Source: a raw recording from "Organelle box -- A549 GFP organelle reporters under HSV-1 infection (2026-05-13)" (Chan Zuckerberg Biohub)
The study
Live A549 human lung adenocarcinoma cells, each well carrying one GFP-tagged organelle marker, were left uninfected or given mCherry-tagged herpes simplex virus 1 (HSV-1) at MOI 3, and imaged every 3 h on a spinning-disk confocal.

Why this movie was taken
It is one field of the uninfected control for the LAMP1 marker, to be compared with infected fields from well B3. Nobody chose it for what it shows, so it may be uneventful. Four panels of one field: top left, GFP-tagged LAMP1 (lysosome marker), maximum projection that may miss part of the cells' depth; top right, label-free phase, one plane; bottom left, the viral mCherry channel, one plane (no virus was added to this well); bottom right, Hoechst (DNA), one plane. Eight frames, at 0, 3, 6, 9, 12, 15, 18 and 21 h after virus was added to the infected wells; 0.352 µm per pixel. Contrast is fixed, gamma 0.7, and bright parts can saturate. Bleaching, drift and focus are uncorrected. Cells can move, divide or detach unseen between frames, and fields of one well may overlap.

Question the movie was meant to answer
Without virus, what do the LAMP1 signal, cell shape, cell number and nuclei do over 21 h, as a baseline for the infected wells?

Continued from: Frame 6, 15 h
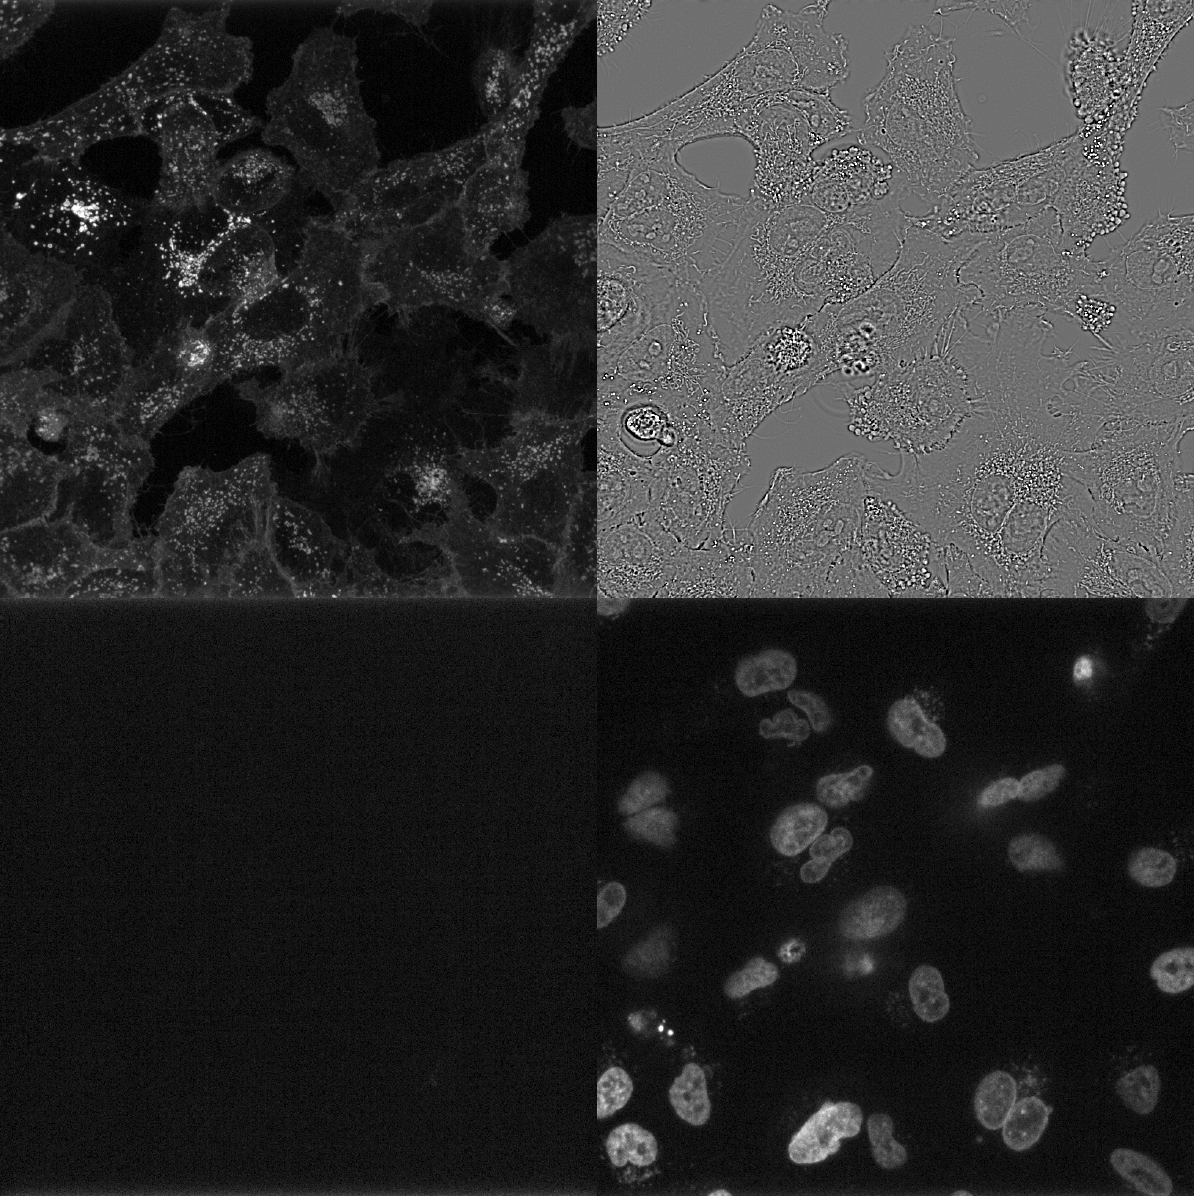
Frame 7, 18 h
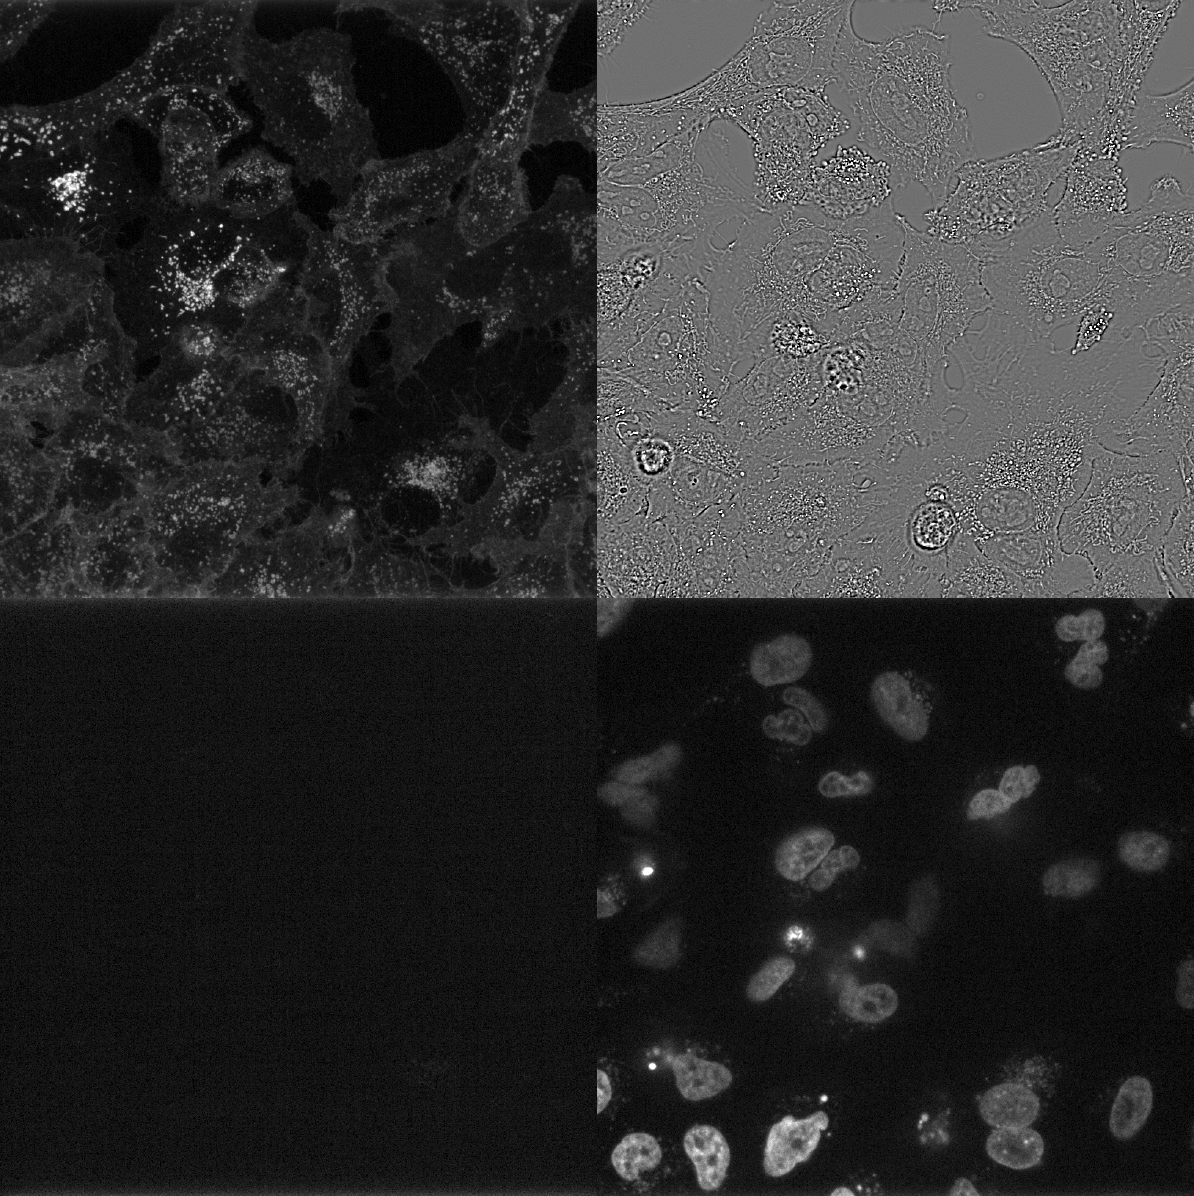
The uninfected sheet is closing while individual cells still divide or die. The lower gap is now covered: the ruffled cell on its far side has lost its spiky margin and spread in, its nucleus shifting roughly 20 µm, so migration and spreading, rather than new cells, probably account for most of the closure.

The rounded top-right cell has respread, and two lobed nuclei lie together where its compact DNA was, with nearly equal Hoechst signals that are each about a third of the single large nucleus present there at 12 h. That favours mitosis over death, though a single binucleate cell remains possible because no division was seen. Beside the central bodies, a large nucleus has given way to two dim, out-of-focus, adjoining nuclei, which could be another division or cells sliding over one another.

Near the bottom, the narrow, beaded cell and its small nucleus are gone. A rounded body with dim, fragmented DNA lies nearly 20 µm away, probably that cell undergoing apoptosis. Another body with intense DNA appears on the left, its origin unclear. In the central body, DNA has become brighter and LAMP1 weaker by about a third, fitting progressive breakdown of a corpse, though focus could contribute.

Living cells keep punctate, often perinuclear lysosomes, and the viral channel stays blank.

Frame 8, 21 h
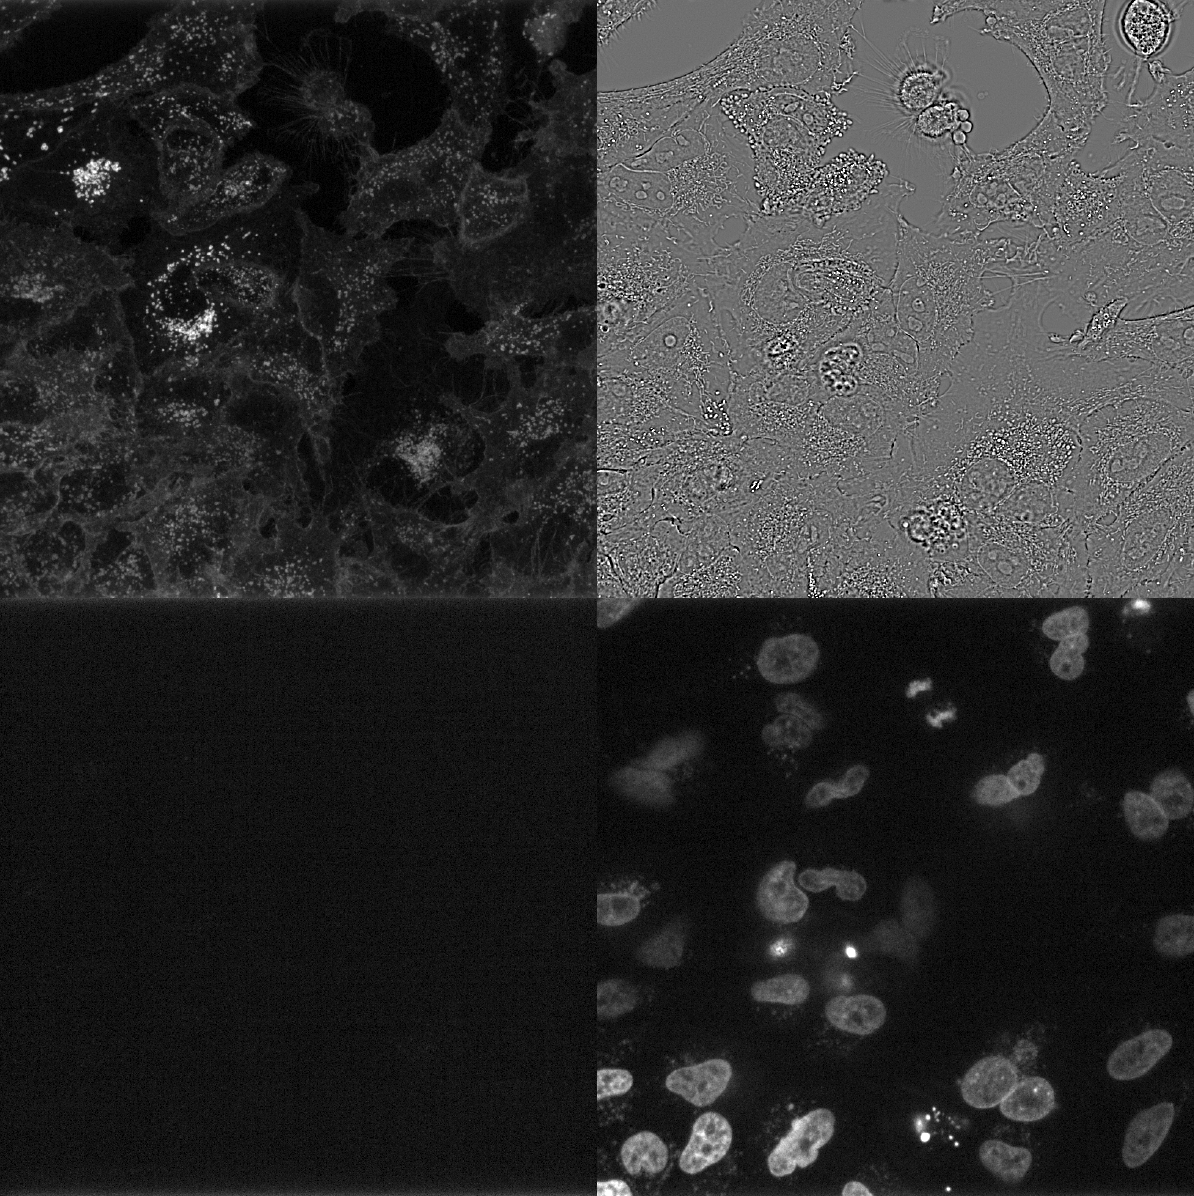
One uninfected cell is caught dividing, the first unambiguous mitosis in this field. The broad cell at the upper gap had a large oval nucleus at 18 h. Now two parallel, condensed chromatin plates of similar Hoechst signal lie about 13 µm apart in two joined, rounded, blebbing halves, fitting late anaphase or telophase with cytokinesis under way. Radiating retraction fibres carry LAMP1 signal, probably surface protein, and keep the rounded cell tethered. Its withdrawal enlarges the gap.

The body near the bottom now has brighter, scattered DNA fragments, strengthening apoptosis. Both intense DNA spots on the left have gone, perhaps through detachment or clearance. A new rounded, tethered body at the upper right has compact, off-centre DNA and could be dying or mitotic.

In the central LAMP1-bright cell, lysosomes curve around a newly indented nucleus beside a lobed one. In phase the neighbour is a lens-shaped body with concentric borders, wrapped by the bright cell's granular, thread-like organelles. Cell-in-cell engulfment would explain this, since a crescent-shaped host nucleus is typical of entosis (PMC10907354), but overlap of two cells remains possible. The viral channel stays blank, so rounding, DNA condensation and death all occur without HSV-1.

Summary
These uninfected A549 cells behave as a motile epithelial population: they adhere, retract, respread, divide and die, while lysosomes carry cargo and move around the nucleus, as known from other work. At 0 h they form loose islands. By 6 h cells migrate in and bridge gaps, although some contacts later break. Two cells retract sharply at 12 h and respread by 15 h, and the lower gap closes by 18 h, mainly through migration and spreading. At 21 h, separated chromatin plates in two joined, rounded halves show one clear division. Earlier, condensed DNA is followed by paired nuclei of equal Hoechst signal at the left edge (12–15 h) and top right (15–18 h), probably two more mitoses. Death runs alongside growth: a rounded body with compact DNA appears at 3 h, others follow at 15 h, and DNA fragments scatter near the bottom at 18–21 h, fitting apoptosis. In living cells LAMP1 stays punctate, but its arrangement shifts between one-sided, ringed and compact perinuclear clusters, probably by microtubule transport.

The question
The movie answers partly. Lysosomes stay punctate throughout, with large differences between cells, but LAMP1 is not flat: its mean signal within cells falls by about 30% over 21 h and the brightest puncta dim by nearly half, while the whole-field total rises by about a tenth because cells cover more of the view. Three other uninfected fields of this well show the same fall within cells (30–41%), so any infected-well decline must be compared with it. Bleaching, thinner cells, focus or real loss could cause it. Cells go from islands covering about half the field at 0 h to a nearly continuous sheet by 18–21 h, with retraction or rounding at 0, 12, 15 and 21 h. Nuclei in view, partial ones included, rise from about 24 to the high thirties, but immigration and division cannot be separated. Most stay oval or lobed; condensed, clumped or fragmented DNA is occasional and occurs at most time points. The viral channel stays at background. One field with 3 h gaps cannot give baseline rates, or say what infection changes.

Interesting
1. Paired nuclei persist. The large lower cell has two throughout, from 0 to 21 h; the left-edge cell has bar-like DNA at 12 h, then from 15 to 21 h two adjacent nuclei sharing one lysosome cluster. This could mean failed cytokinesis. I am fairly confident the lower cell is binucleate, less so about the cause. Test with a membrane marker and 5–10 min imaging.

2. The LAMP1-bright central cell has a second nucleus beside its own from 12 h, and by 21 h its nucleus is indented and its lysosomes and other organelles curve around a lens-shaped neighbour. A crescent host nucleus is typical of entosis (PMC10907354), but overlap could also explain this; confidence is low to moderate. Test with z-stacks and two-colour mixed cultures.

3. At 15 h a body on the central strip has granular DNA within concentrated LAMP1; by 18 h its DNA brightens as LAMP1 weakens. Neighbours may digest corpses, or the dying cell's own lysosomes may collapse around its DNA. Confidence is low to moderate. Test with pH-sensitive-labelled apoptotic cells, caspase reporters and lysosomal inhibition.

